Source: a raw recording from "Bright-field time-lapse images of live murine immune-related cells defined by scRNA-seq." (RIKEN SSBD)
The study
Single live mouse cells were filmed in bright field (Nikon Ti2-E, 20x objective), then isolated by an automated cell picker and profiled by single-cell RNA sequencing, which gave each cell its type. One set covers three cell lines (T cell, leukemia, hematopoietic progenitor), the other primary blood mononuclear cells.

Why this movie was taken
It is one of many recordings pairing a cell's live appearance with its sequencing-defined type, and was not chosen for any event. This cell was assigned to the T cell line; the three lines were apparently imaged as a mixture (inferred from the file name). No treatment, stimulus or control is recorded; medium, temperature and substrate are unknown. Greyscale is transmitted light in one focal plane; brightness is optical contrast that depends on focus, not a reporter. There are 30 frames, 1 min apart, 0 to 29 min. The 32 x 32 µm crop was enlarged 4x (bicubic) to 0.08 µm per pixel from 0.32, so enlargement adds no detail. Contrast is fixed and no frames were dropped or averaged. The crop appears re-centred on the cell each frame (inferred), so travel across the dish cannot be read.

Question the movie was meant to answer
What do the outline, visible internal texture and surface of this cell look like, and do they change over 29 minutes?

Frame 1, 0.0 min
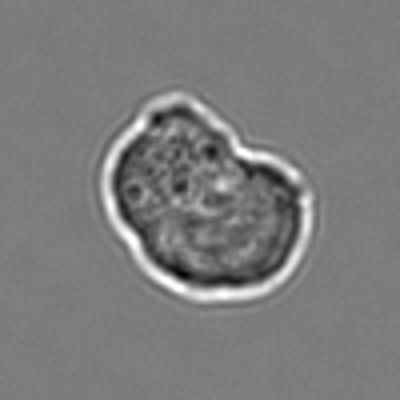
This is a single mouse T-line cell, a cultured lymphoid cell whose shape is set mainly by the actomyosin cortex beneath its membrane. Myosin II tension rounds such a cell, while local actin assembly pushes out protrusions and local weakening of the cortex lets blebs swell. In other T cells, polarisation typically carries the nucleus forward and gathers the centrosome, Golgi, mitochondria and vesicles behind it, in the uropod. With no stimulus recorded, the movie probes how far this cell remodels its surface and rearranges its organelles on its own over 29 minutes.

At the start the cell is intact and asymmetric, about 16 µm long, with a sharp, continuous edge. A cleft notches one flank, a shallower dent lies roughly opposite, and a blunt bulge caps one end, so cortical tension is probably uneven around the cell. Round inclusions, probably vesicles, lysosomes or lipid droplets, crowd the lobe bearing the bulge. The other lobe is smoother and probably holds the large nucleus, though no nuclear envelope can be traced with confidence. The paired indentations could suggest a division furrow, but the unequal contents of the lobes fit a polarised interphase cell better. One frame cannot show whether the bulge is extending or retracting.

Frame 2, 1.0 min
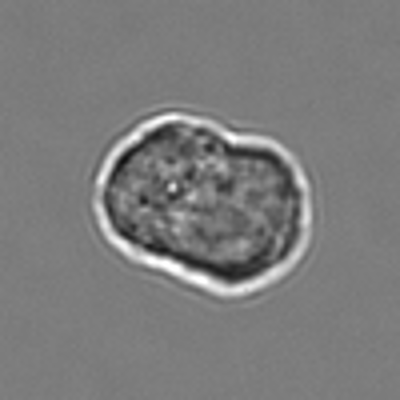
The cell takes back its blunt bulge within a minute, turning the uneven end of the inclusion-rich lobe into a smooth curve. The bulge was therefore short-lived, probably a bleb that the actomyosin cortex rebuilt and pulled in, or a small actin-driven protrusion that collapsed; the outline alone cannot separate these. The cortex is also remodelling elsewhere: the cleft becomes shallower, and the dent opposite flattens into a nearly straight flank that meets the smoother lobe at a blunt corner. A division furrow would be expected to deepen, so this weakens that reading.

The cell keeps its polarity, with inclusions still crowding the same lobe and the other lobe still smoother. The inclusions have changed their arrangement, and one now appears as a sharp bright point, but at one-minute spacing they cannot be matched one by one. Transport, cytoplasmic flow or movement through the focal plane could all contribute, as could slight rolling of the whole cell, whose long axis has also turned.

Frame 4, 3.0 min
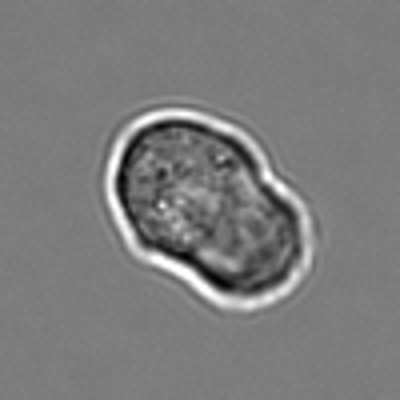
The cell is pinching itself into a clearer two-lobed shape, drawing in its surface on both sides of a waist. The flank that had nearly straightened is already concave at 2 min and more so at 3 min. The opposite cleft becomes shallow at 2 min, while shifting toward the smoother lobe, then sharpens again. Myosin II probably contracts a band of cortex here, though weaker cortex and outward pressure in the lobes on either side could produce the same waist.

The cell also lengthens slightly and its smoother lobe narrows, as if contents were being squeezed along its axis. Inclusions remain concentrated in the larger lobe, and a bright point persists there, perhaps the same organelle, so the cell keeps its polarity.

The returning waist makes my earlier argument against a furrow less secure, but the intermittent cleft and unequal lobes still favour cortical remodelling in an interphase cell. The long axis turns further, by active turning or passive rotation.

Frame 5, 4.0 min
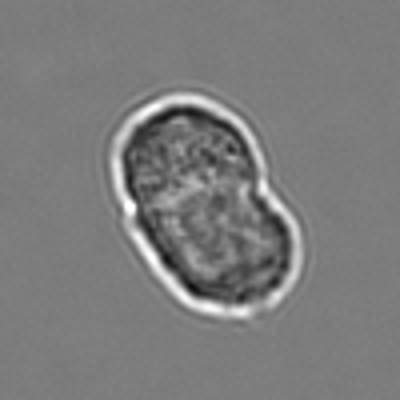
The cell's constriction has shifted toward the inclusion-rich end, so that lobe shrinks while the smoother lobe widens. On one flank the broad hollow fills out to a nearly straight edge and a small, sharp notch appears nearer the inclusion-rich lobe; on the other, the cleft sharpens. Either the contracting cortical band moved along the cell, or one band relaxed as another formed. Cytoplasm was probably pushed through the waist, since the smoother lobe gains width with little change in total length.

Other migrating lymphocytes pass constrictions rearward as they crawl, and this shift fits that if the inclusion-rich lobe is the rear; without travel data this stays a guess. Lobe size now argues less against a division furrow, but the moving waist and unequal contents still do.

Inclusions remain on one side of a paler band across the waist, possibly the nuclear margin. The bright point is no longer identifiable, perhaps having left focus. The long axis turns further, and rolling could contribute to the apparent shift.

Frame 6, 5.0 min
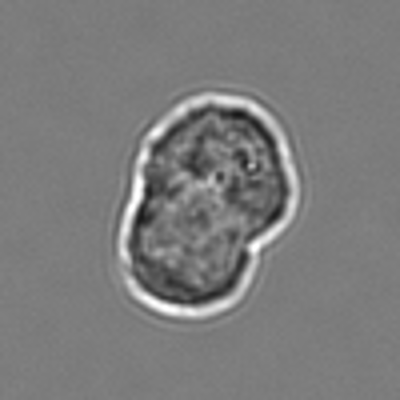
The cell is now contracting its waist one-sidedly: one cleft cuts deeper and lies closer to the smoother end, while the sharp notch on the other flank relaxes into a shallow hollow with a slight corner near the inclusion-rich end. Cortical tension has probably become uneven between the flanks. Between them, the inclusion-rich lobe bulges out into a shoulder beside the cleft and the smoother lobe narrows, so cytoplasm probably flowed back with little change in length.

This partly reverses the previous minute's shift, weakening my guess that a constriction was passing steadily rearward; the one-sided cleft also fits cytokinesis poorly. The long axis turned by roughly 50°, carrying the inclusions with it, but rotation in the plane alone would not deepen one cleft and smooth the other; rolling might contribute.

Inclusions remain concentrated in the same lobe, so polarity persists. A bright point beside dark granules is sharp again, consistent with an organelle returning to focus, though its identity is uncertain.

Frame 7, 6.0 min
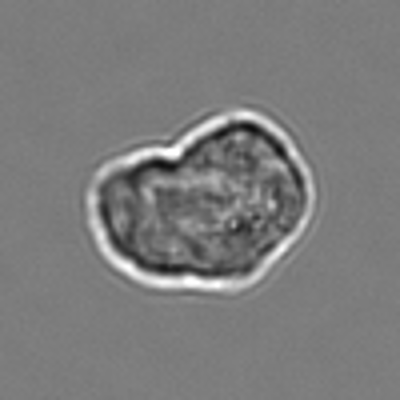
The T cell has switched its one-sided constriction to the other flank: the deep cleft is nearly gone, leaving a straight edge with a slight kink, while the formerly shallow hollow opposite has sharpened into a notch. Myosin tension probably eased in one patch of cortex as contraction or local yielding grew in the other, with contents redistributing at nearly constant length.

The long axis turns by roughly 50 to 60°. A half-roll about that axis could also swap the flanks, but a bright point with dark granules stays on the side of the former cleft; if it is the same cluster, remodelling is likelier. This alternation further weakens the furrow reading.

The inclusions still favour the same lobe, so polarity holds. A dark arc now separates a pale cap from the rest of the smoother lobe, perhaps the nuclear margin, a surface fold, or old cortex behind a newly expanded bleb; one focal plane cannot tell.

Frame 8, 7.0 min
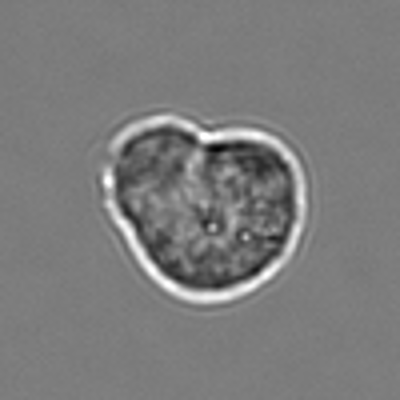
The T cell is drawing itself into a more compact, heart-like shape, shortening along its axis while its contents spread sideways. The flank opposite the notch, almost straight at 6 min, now swells into a broad smooth curve around the larger lobe, with only a shallow dent beside the smoother lobe. Contraction of the cortex along the axis, or loss of whatever held the cell elongated, could produce this. The notch probably persists from the last minute, turning with the cell, so one patch of cortex stays tight or folded while the rest relaxes. With no matching cleft opposite, a division furrow becomes less likely still.

The dark arc and pale cap have gone. That fits a transient fold or a bleb whose old cortex disassembled better than a stable nuclear margin, though a focus change could also hide them. At the smoother lobe's tip the rim is interrupted, perhaps by a small, thin protrusion.

Granular texture still favours the larger lobe, but one of two sharp ringed inclusions lies near the cell's centre, so organelles are probably redistributing as the cell rounds.

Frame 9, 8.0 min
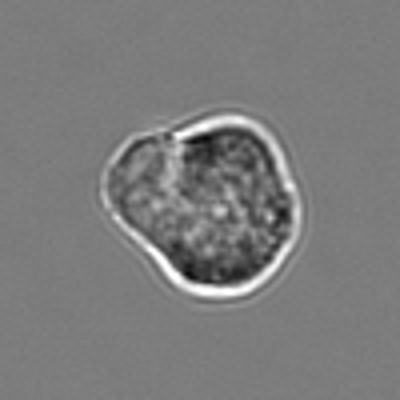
The T cell is tapering its smoother lobe while the notch beside it opens out, so the lobe now differs from the body more in its surface than by a pinched waist. The notch becomes roughly half as deep and sits nearer the lobe's tip, and the opposite flank turns from a slight dent into a long, shallow hollow. Cortical tension has probably eased at the notch and spread along the other side. A division furrow would be expected to deepen here, so this again favours cortical remodelling.

The smoother lobe shrinks in outline and its rim becomes thin and faint, as if the lobe had flattened or tilted out of focus. Some cytoplasm probably moved into the larger lobe, which becomes more angular. A pale band runs inward from what is left of the notch, more clearly than a minute ago; it could be a fold continuing over the cell surface, so the pale band at 4 min need not have been a nuclear margin.

The interrupted rim at the tip has closed, consistent with a brief protrusion or a focus change. Dark granules now gather against the far side of the larger lobe, so polarity persists.

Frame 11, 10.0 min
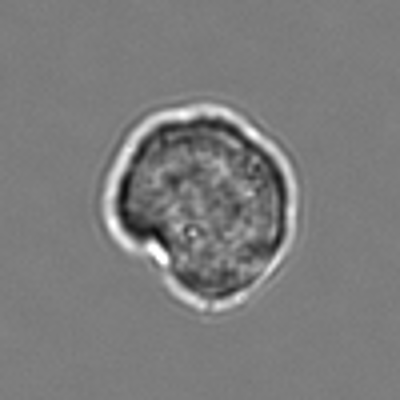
The T cell dissolves its waist and rounds up, taking the smoother lobe into one nearly circular body. At 9 min a waist still sets that lobe apart, with the pale band reaching most of the way across its base and small puckers on the flank that was a shallow hollow. In the same minute the rim around the larger lobe's free edge becomes thinner and roughly 40% fainter, with a pale margin inside it, so this stretch of surface has probably softened or flattened, though tilt could contribute. By 10 min the older notch has opened into a convex edge, the band has gone, and one sharp notch remains on the puckered side. Cortical tension probably eased around most of the waist while one patch stayed contracted or folded, though rolling could contribute. The band vanishing with the waist supports a surface fold, and a waist that dissolves argues strongly against cytokinesis.

A very dark body appears near the far margin at 9 min and is gone a minute later, leaving only small granules there. It may be a lipid droplet or vesicle crossing focus. Texture is now more even across the cell, with a ringed inclusion near the notch, so the polarity I called persistent is less clear.

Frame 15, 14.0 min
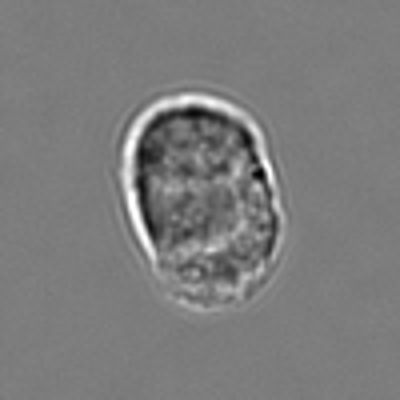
The T cell pushes out a smooth, pinched lobe, turns it into a thin, ruffled end, then draws itself into an oval. At 11 min the lobe swells out with a taut, rounded edge and a waist. It lies beyond the surviving notch, over 100° around the cell from where the earlier lobe was absorbed, while granules near the margin have shifted only about 30°. It is therefore more likely a new bulge from the stretch of surface that softened at 9 min than the old lobe returning, though a fast roll could mimic this. By 12 min its rim turns thin and ragged, with tiny spikes at the tip and pale creases across its base. By 13 min the notch has opened, the lobe merges broadly with the body, and rim contrast there is down to about a third. Most narrowing follows in the last minute.

This suggests a shift from pressure-driven bulging to actin-driven ruffling, perhaps with flattening onto the substrate. Tilt out of focus could thin the rim, but not easily explain the ragged edge. Calling this end a leading edge is a guess, since granules and a ringed inclusion lie inside it, and organelles are usually excluded from lamellipodia.

A dark body returns beside one flank, consistent with an organelle drifting through focus.

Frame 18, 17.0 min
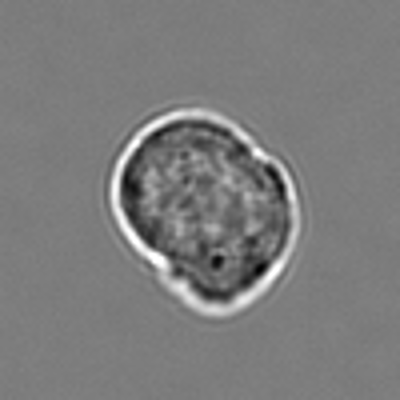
The T cell gives up its ruffled end and returns to a taut, rounded form. By 15 min that end has narrowed to a thin-rimmed taper, still creased inside, while one flank hollows and then juts into a shoulder. A minute later the end is a smooth, firmly outlined cap and most creases have gone. Actin-driven ruffling has probably collapsed as a tensed cortex formed beneath the membrane, though a focus change could add to the thicker rim. The end did not keep extending, which weakens my leading-edge guess.

In the last minute the cell shortens and widens, leaving small notches on opposite flanks at different distances from the tip. Local contraction or folding could make these, and their offset fits a division furrow poorly.

The dark body on the flank sits beside a pale crease at 16 min, so it may be a membrane fold rather than the drifting organelle I suggested. Near the tip, a bright point gives way to a dark one, perhaps the same refractile organelle crossing focus.

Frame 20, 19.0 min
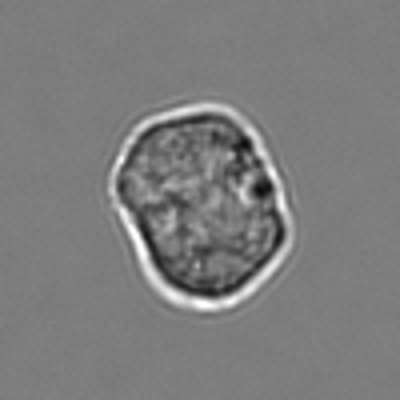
The T cell relaxes both offset notches within a minute, then becomes angular as its flanks flatten and draw inward. As the notches open at 18 min, the end opposite the former tip pushes out a shoulder with a thin, uneven rim, perhaps a small bleb or protrusion. By 19 min that rim is firmer and a shallow hollow lies below the shoulder, while the other flank is nearly straight and ends in a corner. Cortical tension has probably shifted from small patches to broader stretches of surface, though rolling or weak adhesion could contribute. Notches that vanish this quickly do not behave like a division furrow.

Beside the straightened flank, a dark patch becomes a compact body with a bright crescent, near where a notch had been, so it could be an organelle or a residual fold. Granules now cluster next to it, suggesting organelles are regrouping or entering focus. Near the old tip, the dark point persists at 18 min, then a small bright one appears close by, consistent with the refractile organelle I suggested crossing focus.

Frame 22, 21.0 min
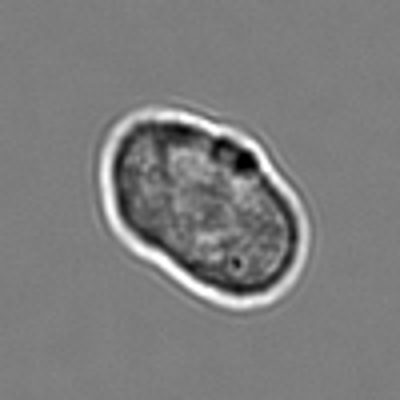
The T cell changes from an angular body into a smooth, elongated bean shape. By 20 min the thin-rimmed shoulder end has swollen into a taut dome, and the hollow below it has deepened into an indentation. The opposite flank loses its corner and bulges outward. This fits cytoplasm being pushed into a weakly supported stretch of cortex while one flank contracts. By 21 min the indentation has shallowed, and the cell is longer and narrower, probably because tension has spread around its girth; tilting could contribute. The long axis has also turned.

A pale band running inward toward the indentation at 20 min is gone a minute later, again fitting a brief surface fold. The dark body stays beside its flank even as that flank bulges, so an organelle, perhaps a lipid droplet, now seems likelier than a residual fold. By 21 min it is larger and joined by a ringed neighbour, while a sharp dark point appears near the old tip, perhaps the refractile organelle back in focus.

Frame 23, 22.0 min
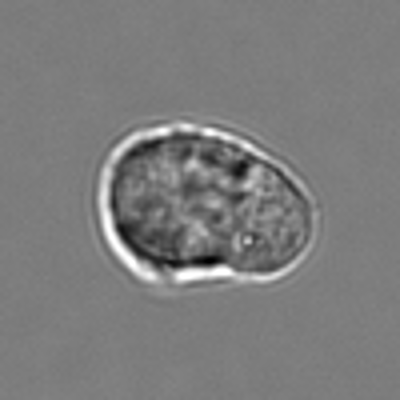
The T cell makes its two ends different again: the end near the old tip becomes a tapered cap with a thin rim, while the opposite end stays blunt and firmly outlined. The refractile point inside the cap flips from dark to bright as the rim thins, so this end has probably changed height, by flattening onto the substrate or tilting. Unlike at 12 min, the cap's edge is smooth, giving little sign of actin ruffling.

The indented flank straightens into a tight, flat stretch that meets the cap at a small step, perhaps because contracted cortex there adjoins a softer, bulging region. At its other end the rim is broken by a faint outward smear, possibly a small protrusion or fold.

The dark body is smaller and sits slightly inside the margin, and its ringed neighbour is no longer distinct. That still suits an organelle leaving focus, so its growth at 21 min was probably optical. Coarser mottling mid-cell could be organelles rearranging or surface folds.

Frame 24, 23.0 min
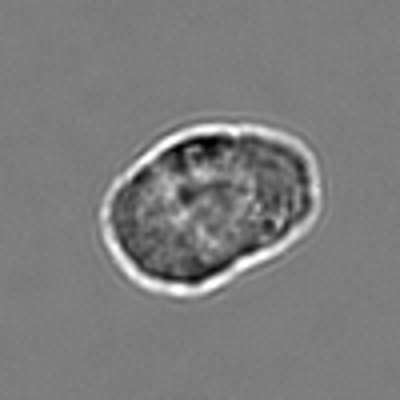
The T cell firms up its tapered cap within a minute while the opposite end stays firm, so the difference between its ends narrows. The cap becomes blunt, its rim contrast roughly doubling though still weaker than at the other end, and the bright refractile point inside it gives way to a dark one. This fits the cap rising or tilting back as its cortex tightens, and means the flattening I suggested at 22 min, if real, was brief.

The tight, flat flank relaxes into a shallow hollow and loses both its step and the faint outward smear, which was therefore a transient protrusion or fold. The other flank straightens instead, with a slight shoulder where it meets the blunt end, so cortical contraction has probably shifted across the cell. The long axis turns by roughly 30°, and rolling could contribute.

The dark body can no longer be separated from dark patches along the straightened flank, so either folding or regrouped organelles could explain them. Faint arcs inside the cap may be surface wrinkles or optical fringes.

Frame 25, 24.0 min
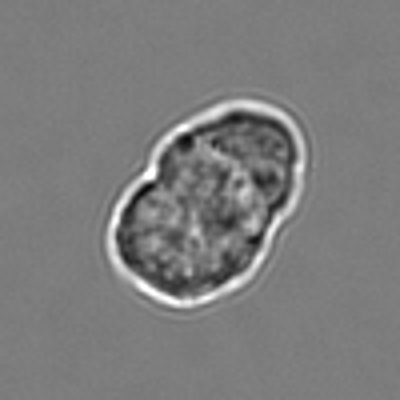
The T cell turns its smooth bean shape into a segmented one within a minute, pinching both flanks as the hollow deepens into an indentation and a sharp notch appears within the opposite, formerly straight flank. Contraction has probably narrowed from a broad stretch of cortex to one patch there while tightening on the hollow side. The indentation sits closer to the cap than the notch does, so the two do not form an opposed furrow.

A pale band runs from the deepened indentation across to the other flank, setting off a rounded, finely textured cap. Such bands have vanished with earlier waists, so this is probably a surface fold, or old cortex at the base of a newly swollen bleb. The arcs inside the cap are gone, as expected of brief wrinkles or fringes.

A compact dark body is distinct again beside the band's far end, either the organelle refocused or part of the fold. The refractile point's place in the cap now holds blurred dark patches, so its identity is uncertain. The long axis turns by roughly 30° again, and rolling could contribute.

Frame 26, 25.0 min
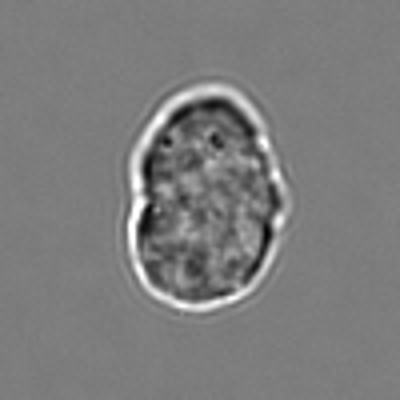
The T cell lets go of its two-sided pinch within a minute, and a small, angular bulge with a thin, faint rim appears beside where the deep indentation was. The indented flank has probably relaxed, and cytoplasm may have pushed membrane out through weak cortex there as a small bleb. A local actin protrusion or an unfolding surface fold could look similar; the bright spots bracketing the bulge may be its creased edges.

The opposite notch persists at about the same depth, roughly 0.4 µm, and its new position fits the turn of the long axis by 35 to 40°, so this patch has probably stayed contracted or folded. The two flanks are therefore being remodelled independently, unlike an opposed furrow.

The pale band has gone and the cap merges smoothly with the body, again favouring a transient fold. The compact dark body remains near its flank, smaller, without the band, which makes an organelle likelier than a fold. A second dark point lies inside the cap, perhaps the refractile organelle refocused, but its position cannot confirm this.

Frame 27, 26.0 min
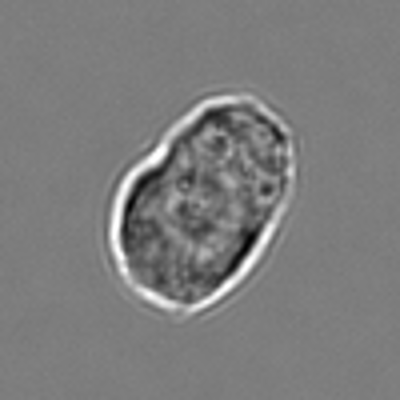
The T cell takes back its small bulge within a minute and pulls that flank nearly straight, with a firm rim. A bleb being retracted as cortex reassembles beneath it would fit this timing; an unfolded crease is still possible. Next to where the bulge was, one side of the cap now has a thin, beaded rim, with a curved crease inside it. Soft surface has probably moved toward the cap, through local flattening, wrinkling or a low protrusion, although tilt could also thin the rim.

The notch on the other flank broadens into a shallow hollow, again at about the place expected from a roughly 30 to 35° turn of the long axis. That patch has therefore stayed indented for three frames while its surroundings relaxed, and still has no opposed partner. The opposite end tapers to a blunt corner.

Two dark, ringed bodies remain in the cap half, perhaps the earlier pair, but their wider spacing leaves the match uncertain. Another ringed inclusion is now sharp mid-cell, so organelles are moving or crossing focus.

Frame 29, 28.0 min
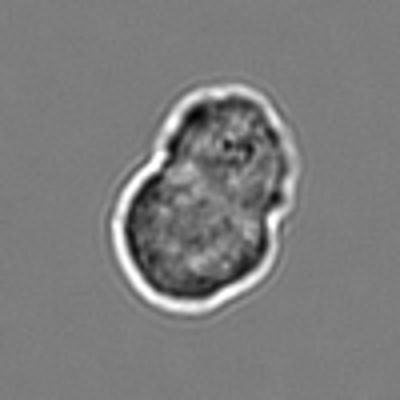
The T cell pinches itself back into two lobes, one flank at a time. By 27 min a sharp notch cuts the firm flank near its junction with the soft cap rim, as the older hollow opposite almost flattens. A minute later that hollow sharpens again while the new notch persists, leaving a waist. Contraction probably began at this mechanical boundary and then strengthened across the cell, though a fold collapsing between two swelling lobes could look similar.

These notches are more nearly opposed than the recent ones, so the older patch now has a partner and the waist looks more furrow-like. Its staggered formation and the earlier waists that dissolved still favour cortical remodelling. Pale patches beside both notches again suggest folded surface.

The cap's thin, beaded rim becomes firmer but irregular, with a small dent at its tip, so its cortex has probably tightened unevenly. Dark granules now cluster inside it; the two separated bodies may have converged, or others entered focus.

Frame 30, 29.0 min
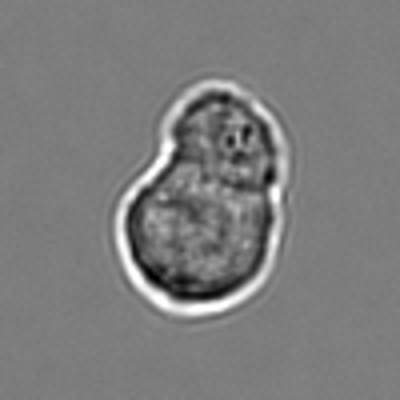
The T cell keeps its two-lobed form but moves the waist toward the cap, which narrows while the larger lobe fills out and its flattened side rounds up. Cytoplasm was probably squeezed from cap to body as contraction shifted along the cortex, although tilting could also shrink the cap's outline. The notch beside the cap's softer rim opens almost straight, while the opposite one widens into a long hollow. The paired waist is thus already becoming one-sided, and the furrow-like look at 28 min was brief.

The cap's rim smooths and loses its tip dent. A dark line now runs partway across its base from the opening notch, probably a fold or old cortex. The granule cluster resolves into three dark bodies around a pale spot, so the organelles had probably not fused.

Over 29 minutes the cell stays whole, continually reshaping its surface with no recorded stimulus; no waist matures into a completed division.

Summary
This T-line cell's shape is probably set by an actomyosin cortex whose local tension, weakness and actin assembly compete with pressure in the cytoplasm. From 0 to 6 min the cell retracted a blunt bulge, then pinched and relaxed its waist, with the deeper indentation changing flanks. It compacted at 7 min, tapered one lobe to a thin-rimmed end at 8 min, absorbed that lobe and was nearly round at 10 min. At 11 min a lobe, probably a different one, swelled out beyond the remaining notch; it became thin and ragged at 12 min and was a taut cap by 16 min. Offset notches at 17 min opened by 18 min, and a smooth bean shape followed at 21 min. From 22 to 26 min the two flanks remodelled separately, including a small bulge that lasted about a minute. Paired notches formed a waist at 28 min that was already becoming one-sided at 29 min. The cell stayed whole and no division completed. Molecular causes are inferred, since nothing was labelled.

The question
The movie answers this partly. It clearly shows the outline changing almost every minute, between notched (0, 6 min), nearly round (10 min), bean-shaped (21, 23 min) and two-lobed (28, 29 min). The surface alternates between smooth, firm stretches and thin, creased or ragged ones (12, 22, 26 min). Internal texture is granular, with ringed or dark inclusions: they crowd one lobe at 0 min, are more evenly spread at 10 and 17 min, and include three dark bodies in the cap at 29 min. Whether organelles truly moved is unclear, because focus, tilt and rolling also change texture. Nucleus, organelle identities and travel cannot be determined. Three other T-line cells in the same set stayed rounder (median length-to-width ratio 1.06 to 1.12, against 1.31 here), so this cell's elongation does not define its type.

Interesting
1. The cell's waists repeatedly form and dissolve within minutes, yet one notch lasted from 24 to 26 min. This could mean roaming cortical contraction with occasional stable patches. The shape change is certain, the mechanism only moderately likely. Imaging labelled myosin II and F-actin, with and without a myosin inhibitor, would test it.

2. Parts of the cell's edge alternate between taut and thin-rimmed, ragged at 12 min but smooth at 22 min. The cell may switch between pressure-driven blebs and actin ruffles, or simply tilt. My confidence is low to moderate. In cytotoxic T cells, lowering Arp3 disrupts lamellipodia and makes blebs dominate (PMC7028084), so Arp2/3 inhibition should remove true ruffles and favour taut bulges; fast three-dimensional imaging of membrane and F-actin would rule out tilt.

3. The inclusions' bias toward one lobe fades mid-movie, and a cluster occupies the cap at the end. Polarity may be lost and rebuilt, but rolling or focus could mimic this, so my confidence is low. In other T cells, lysosomes gather on one side after a chemokine and lie around the nucleus without it (PMC13503823). Labelling the nucleus, centrosome and lysosomes in three dimensions would show whether they keep a common axis as the cell turns.

